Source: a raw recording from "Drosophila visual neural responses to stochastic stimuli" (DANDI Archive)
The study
The authors image neurons of the motion-detection circuit in the optic lobe of living fruit flies during visual stimulation. They alter ion channel expression in single cell types to ask how the timing of excitatory and inhibitory inputs affects the speed tuning of motion detection. T4 cells, selective for moving light edges, receive excitation from Mi1 and Tm3 and inhibition from Mi4 and CT1.

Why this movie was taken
It is one of many recordings, from a female control fly (Mi1_GC6f) with no manipulation listed; other flies have altered channels in Mi1. Mi1 neurons carry GCaMP6f (brighter when calcium rises), seen by two-photon imaging at 930 nm in one grey panel. The clip covers 0 to 59.69 s in 195 frames, about 0.31 s apart, each averaging 4 raw frames at a stated 13 Hz (the series header says 3 Hz, taken to be an error), so faster changes are blurred. It is an excerpt (raw frames 633-1412 of 10105), smoothed by 1 px, with fixed contrast. Stored frames appear already motion-corrected, so black margins and jumps may appear; bleaching is uncorrected. Stripes or uniform flicker are probably stray stimulus light. Scale, orientation and the stimulus shown and its timing are not known. The clip was not chosen for its content and may be uneventful.

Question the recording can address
Does Mi1 fluorescence change over this minute in a control fly and, if so, where and when?

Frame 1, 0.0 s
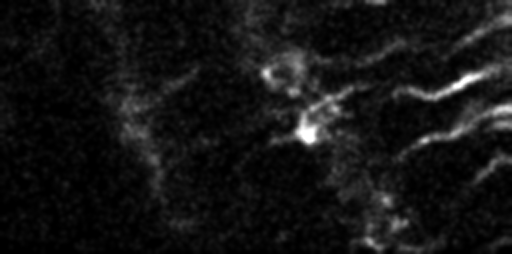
Mi1 neurons are columnar cells of the fly medulla, roughly one per visual column. From other work, each receives input from the lamina neuron L1, which releases glutamate; a light increment reduces that release and relieves inhibition through glutamate-gated chloride channels, with GABA receptors and other inputs also shaping the ON response (PMC6845231), so Mi1 depolarizes. Calcium then enters, and Mi1 excites T4 dendrites in the deepest medulla layer with acetylcholine. T4 compares this fast excitation with input from neighbouring columns, including slower inhibition, so Mi1's kinetics help set its speed tuning. Here Mi1 channels are unaltered, so the recording can show what calcium does in the normal cell.

At the start, several Mi1 cells contribute neurites that run roughly parallel, as expected of neighbouring columns, and lead toward a band of knotted, ring-like arbors; a second, fainter arbor band lies farther along. These bands are probably two of the layers where Mi1 branches (M1, M5 and M9–10), but which is which cannot be told from this frame. GCaMP6f is brightest in one compact arbor swelling and in stretches of two neurites. That could reflect higher resting calcium, more indicator, or simply processes lying in the focal plane, so a single frame cannot establish that these cells are active.

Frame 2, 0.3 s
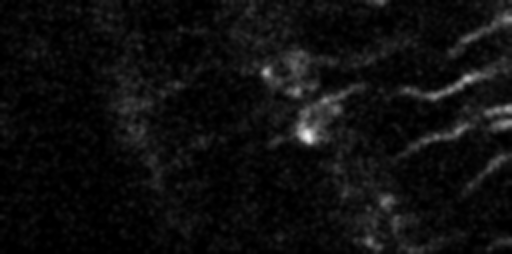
Mi1 fluorescence falls across most of the visible columns within a single 0.3 s step. The two brightest neurites, the ring-like arbors and the fainter arbor band all dim together, while the compact swelling stays the brightest arbor point. A shared fall in calcium could do this. If light dropped over many columns at once, L1 would release more glutamate, Mi1 would hyperpolarize and its calcium channels would close, and GCaMP6f can decay over a few tenths of a second.

The anatomy argues for caution, however. One neurite loses a connecting stretch that was continuous before, while the neurite below it can now be followed farther toward the arbors. Calcium loss alone would not easily produce that mix, so the brain probably moved slightly in depth, bringing different pieces of each process into focus. Calcium may also have fallen, but this one step cannot separate the two; a later recovery with the same segments in focus would favour calcium.

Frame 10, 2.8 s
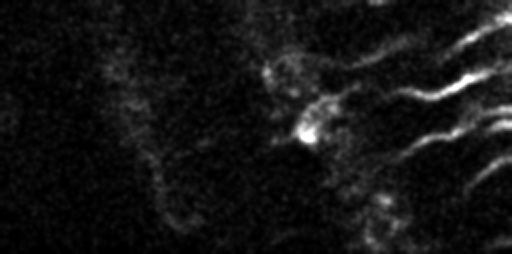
Mi1 calcium probably rises across several neighbouring columns over the last second or so of this interval. The neurites are dim at 1.5 s, then GCaMP6f climbs through 2.5 s and is strongest now. The middle neurite keeps almost the same course as it brightens, which favours calcium over a change of focus. The fainter arbor band gains little, so a uniform rise in stray light is unlikely.

The compact arbor swelling does not follow the same course: it brightens by 1.2–1.5 s, while most neurites are still dim, is weaker at 2.5 s and then brightens again. Columns viewing different parts of a changing scene could receive L1 input at different times, and calcium may also differ between an arbor and its neurite. Small depth shifts still contribute, since the upper neurite's stretch toward its ring-like arbor comes into view. Without the stimulus timing, an ON response is only a guess.

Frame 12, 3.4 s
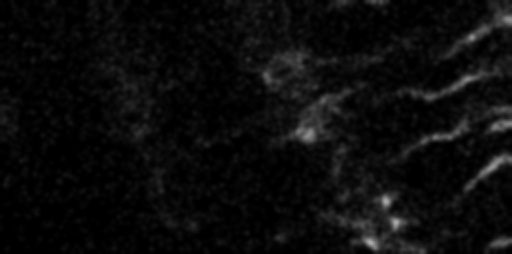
Mi1 calcium probably falls back in most of the visible columns, ending the rise that peaked near 2.8 s. The middle neurite dims modestly by 3.1 s and much further by 3.4 s while keeping its bends, so it fades largely in place, as the earlier rise did. The compact arbor swelling, the ring-like arbors beside it and the fainter arbor band dim too. That speed suits GCaMP6f as calcium channels close and pumps clear calcium, perhaps because L1 is again inhibiting Mi1, though the stimulus is unknown.

The fall is not shared by every column. The lowest neurite stays bright and can be followed farther toward the arbors, and the lowest arbor cluster keeps bright knots, so a uniform loss of stray light does not explain it. Those columns may still hold higher calcium, but the cluster also changes from a ring to separate knots, so a depth shift probably contributes there.

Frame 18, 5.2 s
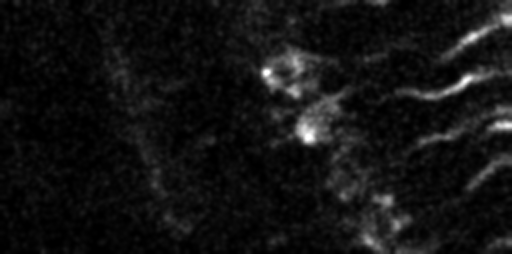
Mi1 calcium probably rises quickly in the upper columns and then stays raised. Most of the gain comes in one 0.3 s step, by 3.7 s, when the ring-like arbor and the compact swelling below it both brighten. They vary only modestly until 4.9 s, and the swelling is strongest now. The ring keeps its open centre and the middle neurite keeps its bends, so much of the change happens in place. A fast rise and a plateau would fit renewed depolarization with calcium entry then balancing clearance, perhaps from reduced L1 inhibition, though the stimulus is unknown. The fall noted at 3.4 s was therefore brief, and a passing focus shift remains possible for it.

The lowest neurite goes the other way, fading from about 4.0 to 4.6 s without recovering fully. Its column may be losing calcium while others hold theirs, but its visible length also shortens, so depth drift may contribute. The fainter arbor band gains little.

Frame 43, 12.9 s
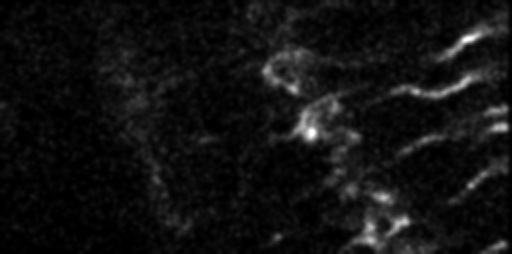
Mi1 calcium probably fluctuates around a fairly steady level rather than holding the plateau I suggested at 5.2 s. GCaMP6f in the middle neurite is strongest at 7.7 s, dims by 8.3 s, partly recovers by 9.8–10.5 s, drops clearly by 11.7 s and is back near its usual level now. It stays in view and keeps its bends throughout, so focus alone is a weaker explanation. The upper neurite and compact swelling first diverge: the neurite is dim at 8.3–8.6 s while the swelling climbs until 9.8 s. Both then share the late dip and recovery, which would fit Mi1 cells briefly hyperpolarizing as L1 inhibition strengthens and then eases, though the stimulus is unknown.

The lowest arbor cluster departs from this: weakest around 9.5 s, it is bright by 11.1 s, before the neurites reach their low, and stays bright. The upper part of the fainter band gains by more than half between 8 and 9.5 s and fades after 10.5 s. Uniform stray light cannot explain these opposite courses. Column-specific input could, but from about 7 s the process leaving the swelling fades while the tail of the middle neurite and the arbors just below the swelling become clearer. That change lasts, so the focal plane probably settled at a slightly different depth.

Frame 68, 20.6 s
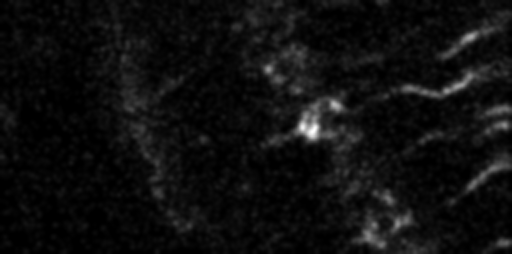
Mi1 calcium probably rises and falls together in several columns twice before the columns separate. GCaMP6f in the middle neurite more than doubles in one 0.3 s step at 13.5 s, joined by the upper neurite, the ring-like arbor and the arbors below the swelling; all fade by 15.1 s, when nearly every part is dim. Another shared rise peaks at 17.5 s. Eased L1 inhibition across neighbouring columns could drive such rises, though the stimulus is unknown.

The columns then follow different courses. By 18.5–18.8 s the upper neurite has faded well below its peak while the compact swelling is bright. The swelling falls by 19.4 s and is strong again now, yet the ring beside it stays dim. The lowest neurite, weakest around 15.7–16.9 s, also ends fairly bright after dipping at 19.1 s. Because each Mi1 is driven mainly by its own column's L1, light varying from point to point could cause this divergence.

The middle neurite keeps its bends, arguing against large movement. Still, the swelling now appears as two lobes with a clearer process leaving it, and the ring has lost part of its outline, so a small depth shift probably contributes to the latest contrast.

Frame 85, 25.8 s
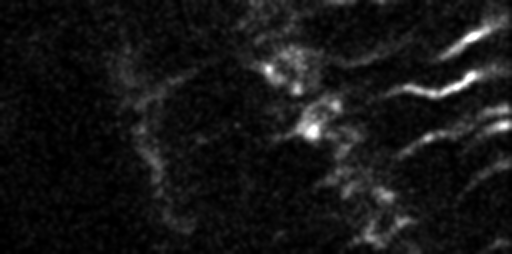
Mi1 calcium probably rises again in the upper columns, while the lowest neurite goes the other way. GCaMP6f in the compact swelling peaks at 21.2 s, falls sharply by 22.5 s and stays low at 23.4 s. The upper and middle neurites and the ring-like arbor then brighten together by 24.0 s. The middle neurite varies little until 25.5 s, after which both neurites jump to their strongest now, as the swelling recovers and the neurite below the middle one brightens along its length. Renewed depolarization of several neighbouring Mi1 cells would fit, perhaps through reduced L1 inhibition, though the stimulus is unknown.

The middle neurite keeps its bends throughout, so calcium explains its gain better than focus. The lowest neurite, bright until 22.5 s, only briefly recovers at 24.0 s and is now faint, which rules out a uniform gain in stray light. The lowest arbor cluster does not fade with it, so that neurite and the cluster need not belong to one cell. In the fainter arbor band, a process joining it becomes clearer and the band's outline sharpens, so a small depth shift probably contributes there.

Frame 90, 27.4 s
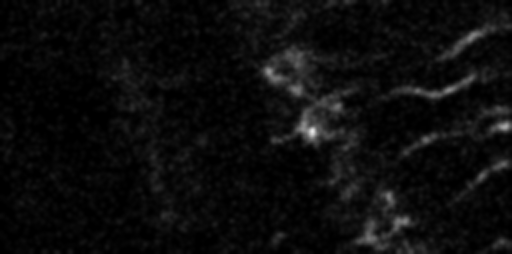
Mi1 calcium probably falls in the upper columns, ending the rise that peaked at 25.8 s, while the lowest neurite holds steady. The upper and middle neurites lose GCaMP6f in two stages: they dim by 26.5 s, change little until 27.1 s, then lose nearly half now. The middle neurite keeps its bends, so it probably fades largely in place, as expected if Mi1 hyperpolarizes and calcium clearance outpaces entry. Stronger L1 inhibition could cause this, but the stimulus is unknown.

The ring-like arbor follows a different course, weakening at first, brightening at 26.8–27.1 s while its neighbours' neurites hold steady, then joining the final drop. The lowest neurite changes little in brightness through that drop and the lowest cluster only modestly, so lost stray light cannot explain everything. That neurite also becomes traceable farther toward the arbors, and a thin process meeting the compact swelling sharpens as the swelling dims, so a small depth shift probably contributes. The fainter arbor band has been fading since 25.8 s, through either lower calcium or lost focus.

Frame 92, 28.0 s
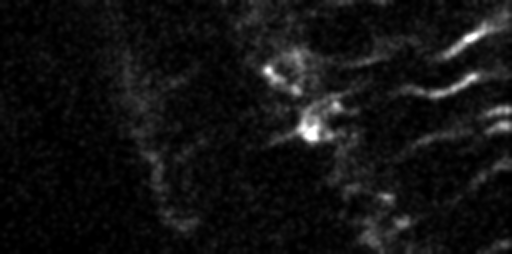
Mi1 calcium probably rebounds in the upper columns within about 0.6 s, so the fall at 27.4 s was brief. GCaMP6f in the upper neurite and compact swelling is already higher by 27.7 s, whereas the middle neurite and ring-like arbor make most of their gain in the next step. The middle neurite keeps its bends and the ring its open centre, so calcium entry during renewed depolarization fits better than focus alone. Eased L1 inhibition could drive it, though the stimulus is unknown.

The fainter arbor band joins in, about doubling, unlike in the rises at 2.8 and 5.2 s. If it belongs to the same cells, the calcium signal may extend to their arbors in another layer. However, a stretch of process leading to the ring also appears, so a depth shift probably helps.

The lowest neurite takes no part, staying nearly unchanged, so added stray light is unlikely. Its neighbouring arbor cluster dims at 27.7 s and then recovers, changing shape as it does, so focus may explain part of that.

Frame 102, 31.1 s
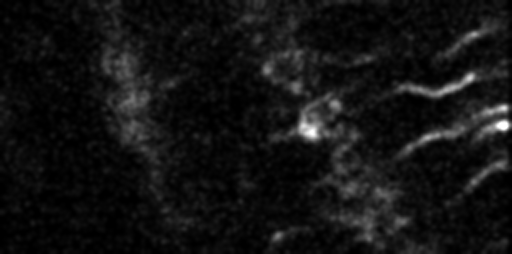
Mi1 calcium probably peaks in the middle column and then falls, while the columns below it gain calcium late. GCaMP6f in the middle neurite and ring-like arbor rises sharply by 28.6 s, stays high at 28.9 s, then drops. The neurite keeps its bends and settles from 30.2 s, as expected when depolarization ends and calcium clearance outpaces entry. Their shared course suggests common input, or even the same cell. The upper neurite instead fades by 29.5 s and recovers only briefly at 30.2 s. The neurites below the middle one are strongest now, so a uniform light change cannot explain the pattern.

The upper part of the fainter arbor band brightens from 29.5 s and peaks at 30.2 s, over a second after the middle neurite. That lag is too long for voltage spreading within one small cell, so other cells or a focus change are likelier. A depth shift probably contributes by now: a new process appears beside the lowest arbor cluster, whose knots have become diffuse.

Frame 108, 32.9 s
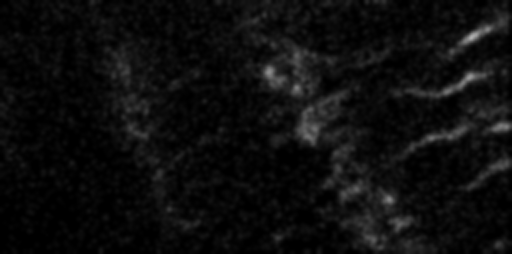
Mi1 calcium probably declines across the middle columns, but in a staggered order. GCaMP6f in the compact swelling and middle neurite holds until 31.4 s, then falls by 32.0 s and changes little afterwards. The neurite keeps its bends, so it probably fades largely in place as calcium clearance outpaces entry. The brightest neurite segment below it stays high until 32.3 s before dropping sharply, and its close neighbour nearly disappears by the end. Cells losing excitatory drive at different times would fit, perhaps as L1 inhibition strengthens column by column, though the stimulus is unknown.

The upper neurite dips, recovers, dips and is bright again now, so the decline is not a uniform loss of light. The fainter arbor band gains a clearer lower curve at 31.4–31.7 s, then fades. Focus probably shifts too: the process beside the lowest cluster almost vanishes, the cluster's knots sharpen again, and the swelling loses its compact bright core and ring outline.

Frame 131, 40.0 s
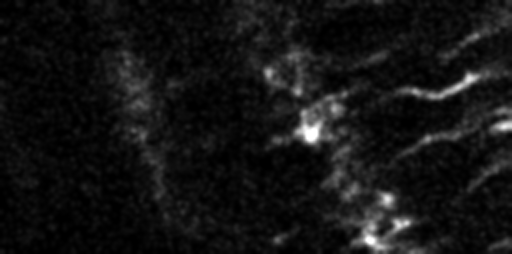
Mi1 calcium probably recovers first in the upper columns, then shifts toward the middle and lowest ones. GCaMP6f in the upper neurite and uppermost ring-like arbor climbs by 33.8 s. The neurite is high from 35.4 s and peaks at 37.8 s, more than double its starting level, before falling with the ring. The compact swelling is strong at 36.3 s and dips by 38.2–38.8 s, but then rebounds to its strongest as the middle neurite brightens, while the upper neurite stays low. The ring and upper neurite have risen and fallen together, so they probably belong to one cell, which weakens my 31.1 s suggestion that the ring and middle neurite might share one. A loop of arbor beside the swelling sends a process toward the middle neurite, but it lies above that neurite's own faint tail, so pairing those two is less certain.

The lowest cluster brightens from 38.5 s, dips at 39.1 s and is strongest now. Column-by-column L1 input could stagger the cells this way, though the stimulus is unknown. The upper part of the fainter band also gains late. The process beside the swelling and the stretch beyond the ring are clearer around 36–38 s than at 32 s, so a slow depth shift contributes.

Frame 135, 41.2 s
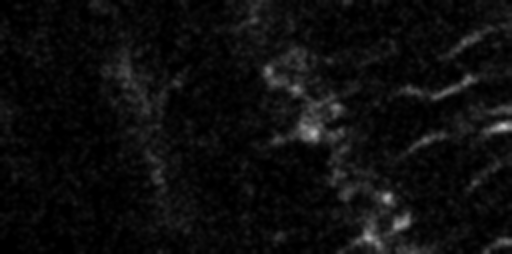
Mi1 calcium probably falls in the middle column and its neighbours, mostly in the last 0.3 s step. GCaMP6f in the compact swelling and middle neurite stays fairly high until 40.9 s, then each loses about half. The upper neurite and the upper member of the close pair drop as much in the same step, and the arbors below the swelling by nearly a third, so the shared fall says little about whether the swelling and middle neurite belong to one cell. Closing calcium channels plus ongoing clearance would fit, perhaps as L1 inhibition returns to several columns, though the stimulus is unknown.

The lowest cluster instead dims steadily from 40.0 s. The upper neurite brightens slightly by 40.9 s before joining the final drop, while the uppermost ring loses less, which weakens my pairing of those two a little. The lower member of the close pair gains signal, so lost stray light cannot explain everything.

Focus probably shifts too: the middle neurite now breaks at its bend, the swelling loses its loop outline, and a side process beside the fading fainter band has become visible.

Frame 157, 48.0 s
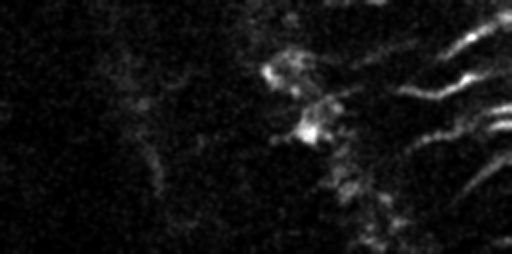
Mi1 calcium probably rises and falls several times in the upper and middle columns, rather than climbing steadily, while the lowest arbors lose it. GCaMP6f in the upper neurite jumps by 43.1 s, falls by 43.7 s, when nearly every visible part is dim, and is strongest at 44.9 s. The middle neurite, compact swelling and uppermost ring recover by then too, and the ring and swelling stay fairly strong to 46.8 s. At 47.4 s nearly everything dims again, then jumps now, with the middle neurite roughly doubling over two steps and the swelling at its strongest. The middle neurite keeps its bends, so depolarization under weaker L1 inhibition would fit its gain, though the stimulus is unknown. Dips shared so widely could be common hyperpolarization, but a brief change in light or focus could also produce them.

The lowest cluster fades from 43.4 to 46.8 s and recovers only partly now, so added stray light is unlikely.

A process from the swelling approaches the middle neurite around 44.6–44.9 s, and another from the ring points more faintly toward the upper one. These allow both pairings, although gaps remain. Focus probably shifts around 44.6 s, when lower neurites change course and the close pair dims, and then largely returns.

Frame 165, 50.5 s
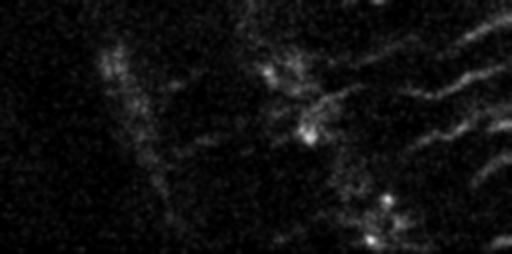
Mi1 calcium probably falls in the upper and middle columns, ending the rise noted at 48.0 s. GCaMP6f in the upper neurite declines from 48.3 s, whereas the middle neurite stays strong until 48.9 s, then fades by 49.5 s and, after a slight recovery, is dim again now. Calcium clearance outpacing entry fits, perhaps as L1 inhibition returns, though the stimulus is unknown.

The compact swelling falls earlier, is weakest at 49.2 s and rebounds sharply by 49.8 s while the middle neurite stays fairly dim; it has faded again now. A process from the swelling reaches almost to that neurite at 49.8–50.2 s. If they are one cell, arbor and neurite calcium may differ locally, but they may be different cells, and focus clearly changes too: at 50.2 s the middle neurite breaks at its bend while the process beyond the ring brightens.

The fainter arbor band gains in its upper part, to about twice its earlier level by 50.2 s, and the lowest cluster regains bright knots, so lost stray light is unlikely. Thin processes between the two arbor bands come and go and one of the close pair almost vanishes, so the same depth shift probably contributes to the band's gain.

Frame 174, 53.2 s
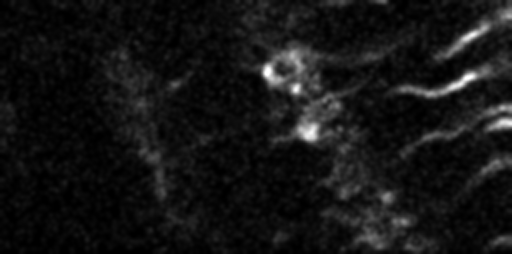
Mi1 calcium probably rises again in the upper and middle columns over the last second or so, but in staggered steps. GCaMP6f in the compact swelling nearly doubles at 52.6 s, the same step in which the middle neurite makes its main gain. The uppermost ring, low at 52.3 s, climbs through each step to 53.2 s, whereas the upper neurite makes its main gain only in the final 0.3 s. The ring has an open centre both when dim at 51.7 s and when bright now, and the middle neurite keeps its bends, so calcium entry fits better than focus alone. The ring leading the upper neurite could mean that input arrives at arbors first, but the swelling and middle neurite show no such lead, and a small depth shift could also stagger them. Weaker L1 inhibition may drive the rise, though the stimulus is unknown.

Other parts differ, so added stray light is unlikely. The neurite below the close pair rises first, more than doubling in one step at 52.3 s, and fades after 52.9 s. The lowest cluster loses its bright knots by 51.4 s and recovers only partly. The upper part of the fainter band has dimmed since 50.5 s, so either its calcium follows a separate course or it has left focus.

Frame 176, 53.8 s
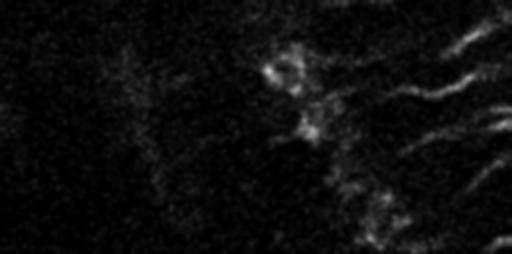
Mi1 calcium probably falls again in the upper and middle columns, so the rise noted at 53.2 s was brief. GCaMP6f in the compact swelling drops by about a third by 53.5 s, while the upper and middle neurites ease only slightly and then lose over a third together in the last 0.3 s step. The middle neurite keeps its bends and the uppermost ring its open centre as they fade, which fits calcium clearance outpacing entry, perhaps as L1 inhibition returns, though the stimulus is unknown. The swelling changes before the middle neurite here, unlike in the rise, when both gained together, so this does not establish that arbor calcium leads.

The lowest cluster and lowest neurite keep most of their signal, so a uniform loss of light is unlikely. Focus probably shifts too: the neurite below the close pair becomes thinner and traceable farther toward the arbors, the upper member of the pair loses its connecting stretch, and the cluster's outline sharpens. The fainter band fades further, through either lower calcium or lost focus.

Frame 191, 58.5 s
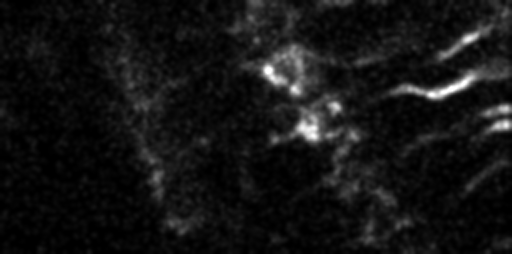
Mi1 calcium probably rises again in the upper and middle columns, in separate rises broken by two shared dips. GCaMP6f in both neurites gains by 54.2 s and has fallen back by 55.4 s. The upper neurite then recovers by 56.0 s and stays fairly bright, whereas the middle one recovers more slowly, to 57.2 s. Both dip again at 57.5 s with the uppermost ring and compact swelling. The middle neurite then jumps at 58.2 s and is strongest now. It keeps its bends, so rapid calcium entry during depolarization fits, perhaps through eased L1 inhibition, though the stimulus is unknown. The 55.4 and 57.5 s dips reach nearly every visible part, so a change in light or focus could explain them equally well.

The swelling nearly doubles in the same 58.2 s step as the middle neurite jumps. With no delay between them at this frame rate, this gives no sign that arbor calcium leads.

The lowest cluster and the lowest neurite are weaker than at 53.8 s, so the final gain is not uniform stray light. The fainter band gains knots in its lower part, and the swelling's side process gains a bead, so a small depth shift probably contributes.

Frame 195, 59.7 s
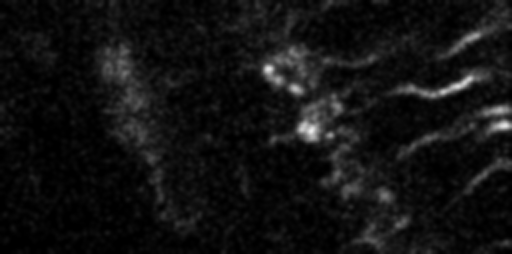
Mi1 calcium probably peaks in the middle column and then falls, while some lower neurites gain signal. GCaMP6f in the compact swelling and middle neurite is strongest at 59.1 s, and both lose nearly half over the next two steps. The neurite keeps its bends, so calcium clearance outpacing entry fits, perhaps as L1 inhibition returns, though the stimulus is unknown. At 59.4 s a process from the swelling runs above that neurite's own tail, which leads toward the arbors below the swelling. Their shared peak alone therefore does not make them one cell. The upper neurite and uppermost ring also dim from 59.1 s.

The neurite that meets the upper member of the close pair and the one below the pair brighten and become traceable farther, so lost stray light cannot explain the pattern. The upper part of the fainter band brightens and broadens abruptly at the end, probably with a depth shift, although calcium could contribute.

Over this minute, Mi1 fluorescence in this control fly changed repeatedly, partly together and partly differently between columns. Part is probably calcium, but focus shifts and the unknown stimulus prevent calling these visual responses.

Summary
Mi1 neurons carry ON signals through the medulla. In other work, light increments reduce glutamate release from L1, relieving inhibition of Mi1 through glutamate-gated channels, with GABA receptors also contributing (PMC6845231); calcium then rises and Mi1 excites T4. Here several neighbouring columns show neurites, a band of ring-like and knotted arbors, and a fainter arbor band.

GCaMP6f fluctuated throughout, without a lasting common trend. Nearly all parts of the upper and middle columns rose around 2.8, 13.5, 17.5, 25.8, 28–29 and 59.1 s, with smaller rises near 40.0, 48.0 and 53.2 s, and dipped at 3.4, 15.1, 27.4, 43.7, 47.4 and 55.4 s. On top of this the columns diverged: the upper neurite peaked alone with its ring near 37.8 s, the lowest cluster at 11–13 and 40.0 s, the lowest neurites around 21.8 and 52.3 s, and the fainter band at 30.2 s. Calcium probably contributed, as the middle neurite repeatedly changed brightness while keeping its bends.

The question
Partly answered. Mi1 fluorescence clearly changes in this control fly, in neurites, ring-like arbors, compact swelling, lowest cluster and fainter band, at the times above. The best evidence for calcium is the middle neurite, which falls and recovers in place at 3.4, 11.7 and 27.4 s. Focus also changed: judging by which connecting processes are visible, the plane differed between the first 6 s and about 8–20 s, returned toward its first depth around 33–46 s, and shifted briefly at 44.6 and 50.2 s. The middle neurite's brightness depended only weakly on that depth change (correlation about −0.3), so this slow drift does not explain most of its fluctuation, although faster movements remain possible. The lowest neurite and cluster largely escaped the shared steps, which argues against uniform stray light or gain. Without stimulus timing or a calcium-independent marker, the changes cannot be attributed to vision or fully separated from motion. In another control recording of the set, Mi1 arbors rose and fell together about every 10 s; no rhythm dominates so clearly here. One fly says nothing about channel manipulation.

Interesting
1. Many steps within 0.3 s are shared by most parts, including the fainter band, whereas the lowest neurite barely joins. Related experiments have shown flies full-field random flicker (PMC6823504), which would drive columns together, but the stimulus here is unknown, and small movements could also be shared. Confidence in the shared steps is good; in the cause, low. Aligning traces with the stimulus log and repeating in darkness would test it.

2. The two arbor bands vary partly separately: the swelling and uppermost ring are bright at 48.0 s while the fainter band is weak, and the band's upper part peaks at 30.2 s, after the middle neurite. Mi1 calcium might be regulated by layer, but different cells in each band or a tilting focal plane are at least as likely. Confidence is low. Fast volumetric imaging with a red structural marker would test it.

3. The uppermost ring and upper neurite follow each other more closely than the shared signal explains, so they are probably one cell. The compact swelling and middle neurite do not clearly do so, and the neurite's tail runs below the swelling's process toward other arbors. Differences between them, as at 49.8 s, may therefore be differences between cells rather than between arbor and neurite. Sparse labelling would settle the pairing.

